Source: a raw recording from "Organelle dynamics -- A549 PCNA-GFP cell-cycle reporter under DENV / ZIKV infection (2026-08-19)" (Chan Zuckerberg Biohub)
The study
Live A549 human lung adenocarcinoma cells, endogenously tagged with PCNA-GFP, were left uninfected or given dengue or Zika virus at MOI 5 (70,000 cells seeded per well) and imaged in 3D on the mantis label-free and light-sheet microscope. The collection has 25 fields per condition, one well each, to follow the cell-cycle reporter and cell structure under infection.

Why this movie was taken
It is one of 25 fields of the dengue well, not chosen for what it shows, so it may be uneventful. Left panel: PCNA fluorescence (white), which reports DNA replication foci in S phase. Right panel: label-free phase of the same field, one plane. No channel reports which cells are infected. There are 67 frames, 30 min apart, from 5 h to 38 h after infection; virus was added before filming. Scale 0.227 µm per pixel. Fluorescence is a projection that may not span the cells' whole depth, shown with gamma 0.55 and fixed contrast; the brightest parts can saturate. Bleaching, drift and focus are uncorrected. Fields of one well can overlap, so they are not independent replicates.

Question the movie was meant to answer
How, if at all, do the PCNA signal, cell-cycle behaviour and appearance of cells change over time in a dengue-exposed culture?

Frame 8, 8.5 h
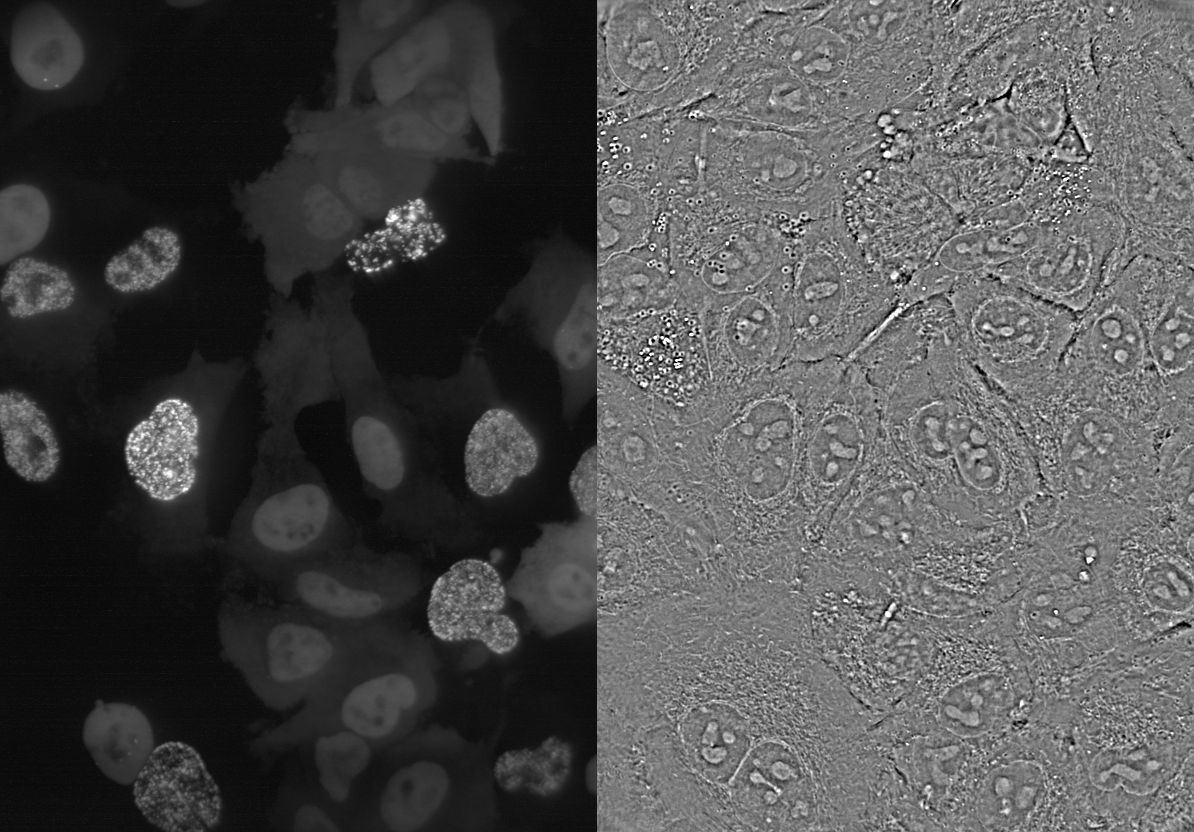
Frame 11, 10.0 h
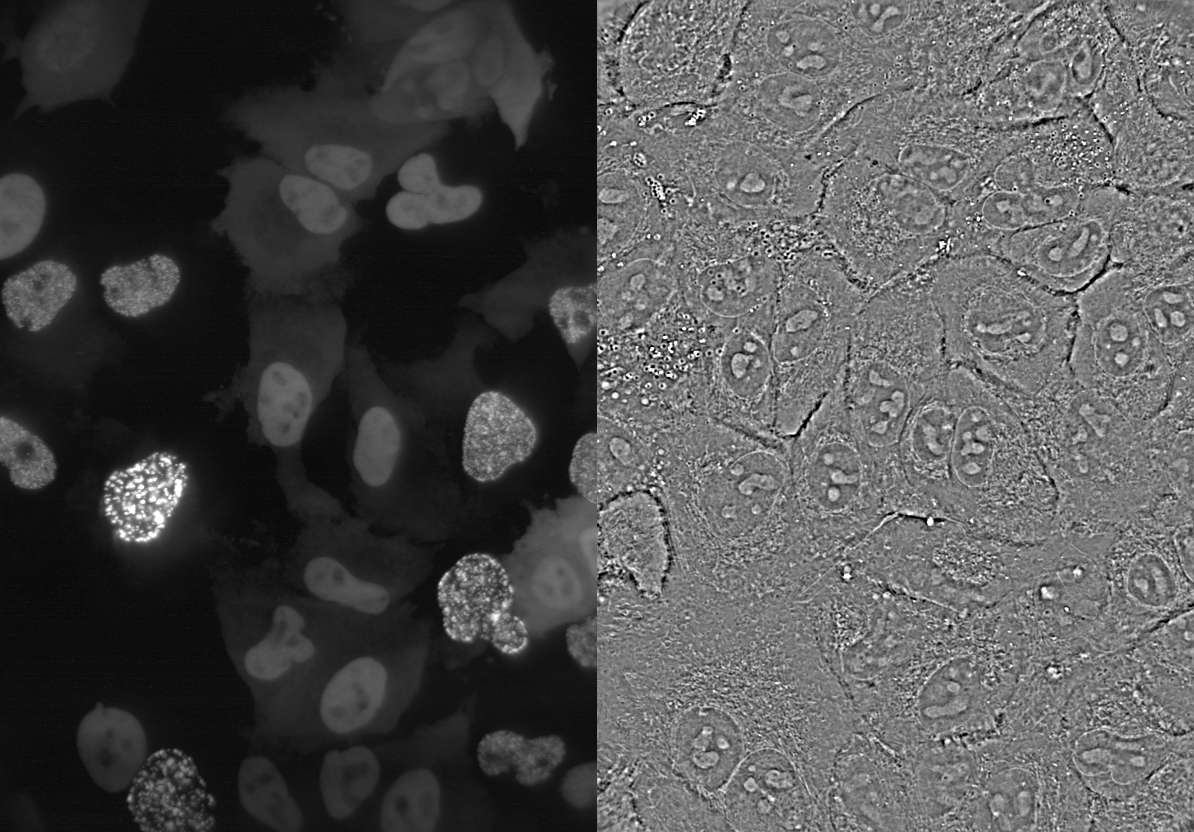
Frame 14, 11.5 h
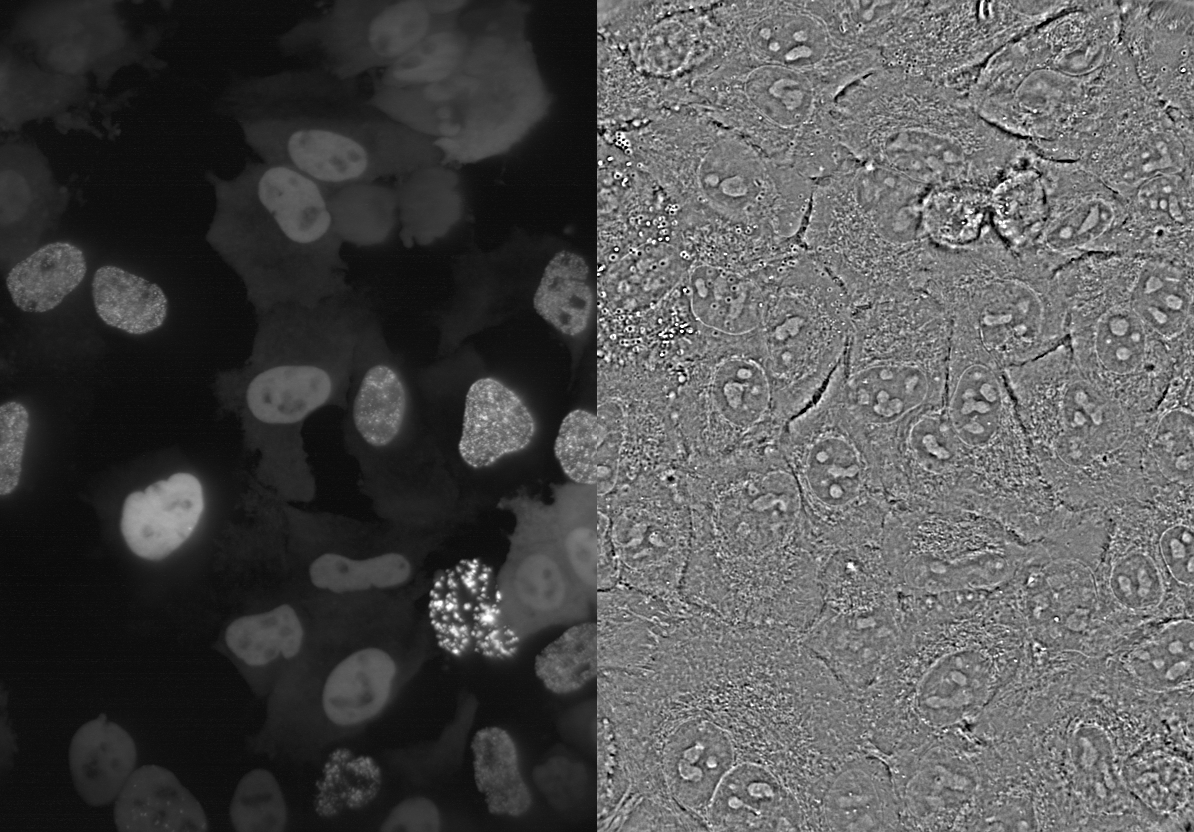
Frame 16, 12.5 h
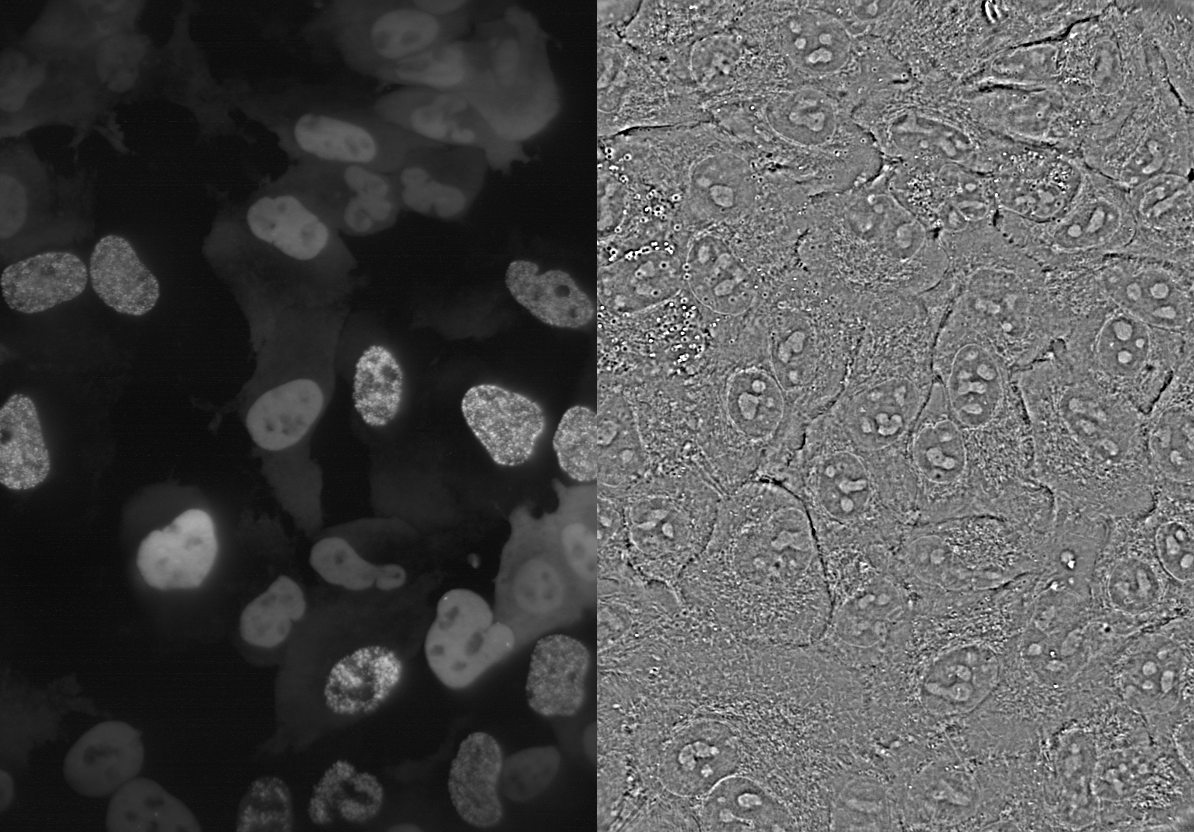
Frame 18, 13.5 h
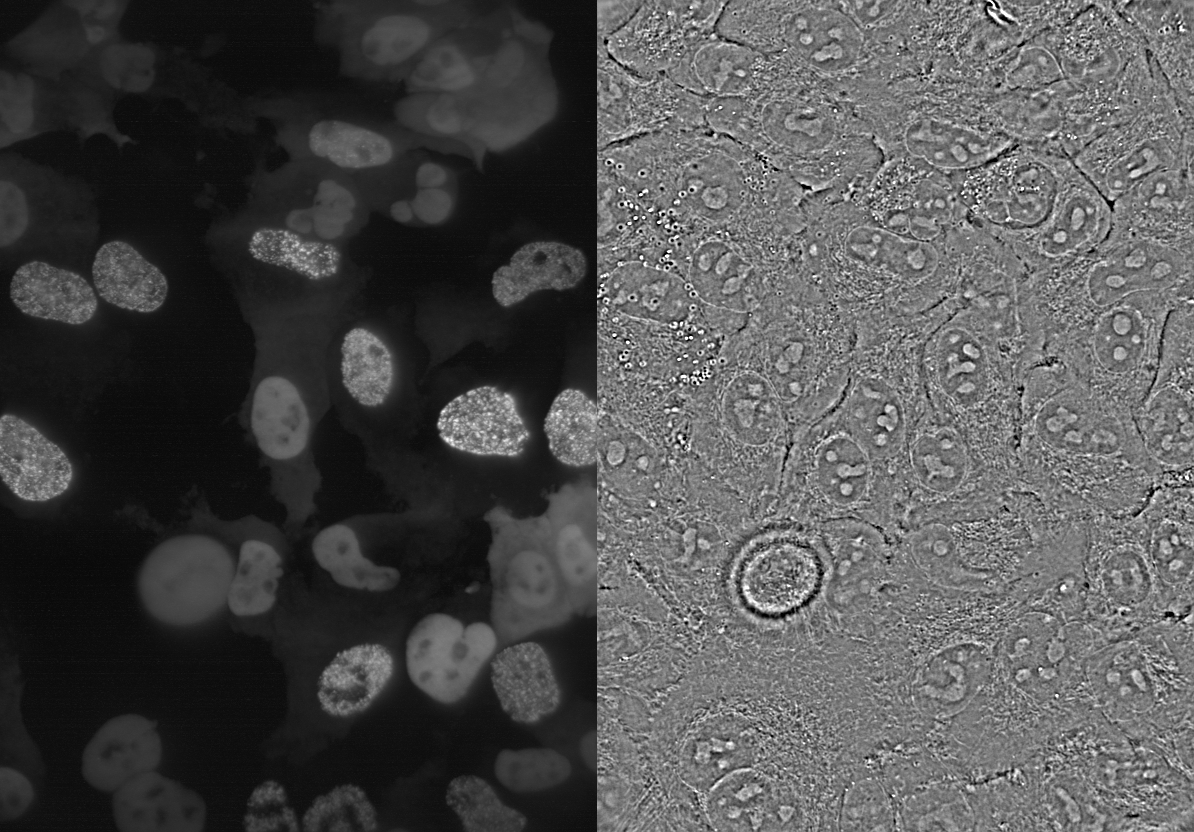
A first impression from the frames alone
Daughters born later seem slower to return PCNA to the nucleus. Seen: daughters born near 7.5 h have distinct PCNA-bearing nuclei within about an hour. The pair born near 19 h still has strong cytoplasmic PCNA at 21.5 to 23.5 h, and the upper-left pair keeps it nearly cell-wide from 28.5 to 38 h. Established: PCNA is re-imported after envelope re-formation, and flavivirus proteases are reported to cleave nucleoporins in other work. Inference: nuclear import or retention may fail progressively as infection advances. This trend rests on few pairs, and some cells already had cell-wide PCNA at 5 h.

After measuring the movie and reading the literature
Some uninfected late-born cells also refill nuclei slowly
In the dengue-exposed well, cells born late in filming return the replication protein PCNA to their nuclei more slowly than cells born early, but two of four late divisions measured in uninfected wells were just as slow, so the delay cannot be put down to the virus on this evidence.

The decisive tests, an infection marker and an independent import reporter, cannot be run on this recording; what follows is a comparison of hand-chosen divisions in one dengue and one uninfected well.

When a human cell divides, PCNA spreads through the cell, and each daughter must return it to a new nucleus. The first reader saw later daughters doing this more slowly in a dengue-exposed field and suggested progressive import failure.

The observation holds. In the main movie the nuclear-to-cytoplasmic ratio at 1.5-3 h after birth falls from about 6 (born 7.5 h) through 3.2-3.6 (14 h) and 1.9-2.3 (19 h) to 1.0-1.2 (28.5 h). The 28.5 h pair reaches only 1.7-2.0 after 9.5 h, although phase shows nuclei early. Across eight dengue divisions in three fields the Spearman correlation is -0.86, about -0.79 without one unreliable edge cell. One early birth in field 0132 was initially slow.

The viral interpretation is not supported. Of four uninfected divisions born at 24 h or later, two were as slow. A pair in field 0026 stays at 1.1-1.3 for most of its first 4.5 h and reaches 2.1-2.6 at 9 h. A pair in 0008 is 1.1-1.3 at 5.5 h, and its earlier ages were judged by eye. The other two refill well (2.2-2.9). Early uninfected daughters were quick, 3.3-4.4 in three daughters. So the slow state exists without virus. Whether it becomes commoner with time in uninfected wells is only suggested: the correlation is about -0.64 over seven divisions, not significant.

Several results lean the other way. The dengue slope is about twice as steep, and three of three late dengue divisions are at or below 1.8, one of them the unreliable cell. The tests that found no group difference (offset p 0.40, slope p 0.17) are underpowered and counted one probable control sister pair twice. A modest viral contribution remains possible. Against simple failure, a dengue daughter born at 24.5 h reaches 3.2 by 5 h.

The cause is untested. Crowding, light dose, abnormal mitosis and a low-PCNA G1 state are candidates. Only a projection was available, and thick cytoplasm in a projection lowers the ratio, so part of the effect could be geometric.

The record makes no such claim and has no paper. The nearest paper opened reports nucleoporin loss in fixed, infected Huh7 cells at 24-48 h (PMC7354628). What is left is descriptive: cell-wide PCNA in a late daughter is not by itself a sign of infection in these movies.

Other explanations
1) Progressive dengue damage to nuclear import. The needed tests (infection marker, independent NLS reporter, nucleoporin stain) cannot be run here. For: known nucleoporin loss at 24-48 hpi in Huh7 (PMC7354628); steeper dengue slope; 3 of 3 late dengue divisions at or below 1.8. Against: 2 of 4 late uninfected divisions equally slow; a dengue daughter born 24.5 h reaches N/C 2.4 at 4 h and 3.2 at 5 h; interphase nuclei in the main field stay bright late, infection status unknown. About 0.15 as an added contribution. 2) Projection or cell thickness: rounded daughters or thick cytoplasm lower N/C. Likely in the first 1-2 h; could also account for part of later differences, untested because only projections were available. About 0.3 as a partial contribution. 3) Abnormal mitosis: for, the slow 24 h control pair has lobed nuclei; against, the slow 0026 pair has smooth nuclei. About 0.3 for some pairs. 4) Low nuclear retention in a low-PCNA G1 state: untested, about 0.3. 5) Bleaching, saturation or display: rejected (within-cell linearised ratio). Rivals 2-4 are compatible with the main reading, so odds do not sum to one.

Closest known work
Nearest, PMC7354628 (opened, passages): DENV and ZIKV reduce or redistribute nucleoporins at 24-48 hpi in Huh7 via NS2B3. Same viruses and proposed target; fixed cells and blots, and the passages read contain no PCNA or daughter time courses. PMC5464964 (opened, passages): endogenous mRuby-PCNA stays low for 8-10 h after mitosis and spreads to the cytoplasm at envelope breakdown. Same kind of reporter in normal cells; no re-entry delay against filming time in the passages read. PMC3966871 (opened, passages): fractionated DENV-2-infected A549; no protein fell significantly in the nucleus while rising in the cytoplasm. Same cell line; bulk, not live. Left as new: only the descriptive observation that PCNA re-entry can take many hours, including in uninfected late-born A549 daughters.

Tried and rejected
Rejected as causes: bleaching, saturation, gamma display and absent nuclei (phase). Measurement problems: point placement is noisy where cells are pale or overlap. Unstable cases are the 7.5 h dengue daughter, the 30.5 h dengue cell, the 19 h pair, control 0008 born 15 h (jitter 0.9-4.0 near a bright neighbour), control 0008 born 24 h (lower daughter 1.6 at 8.5 h, 4.3 at 10.5 h, 1.5 at 13.5 h; upper 1.9 at 7 h, 1.2 at 8.5 h) and dengue 0132. Divisions were hand-selected after viewing, some because they looked slow, and not all were measured, so frequencies and p values are descriptive. One well per condition; fields may overlap. An uninfected cell in 0026 with no visible nucleus keeps cell-wide PCNA for over 12 h after an aberrant division, so cell-wide PCNA need not mean failed import. Not done: automated tracking of every division, Zika, 3D data, viral marker.

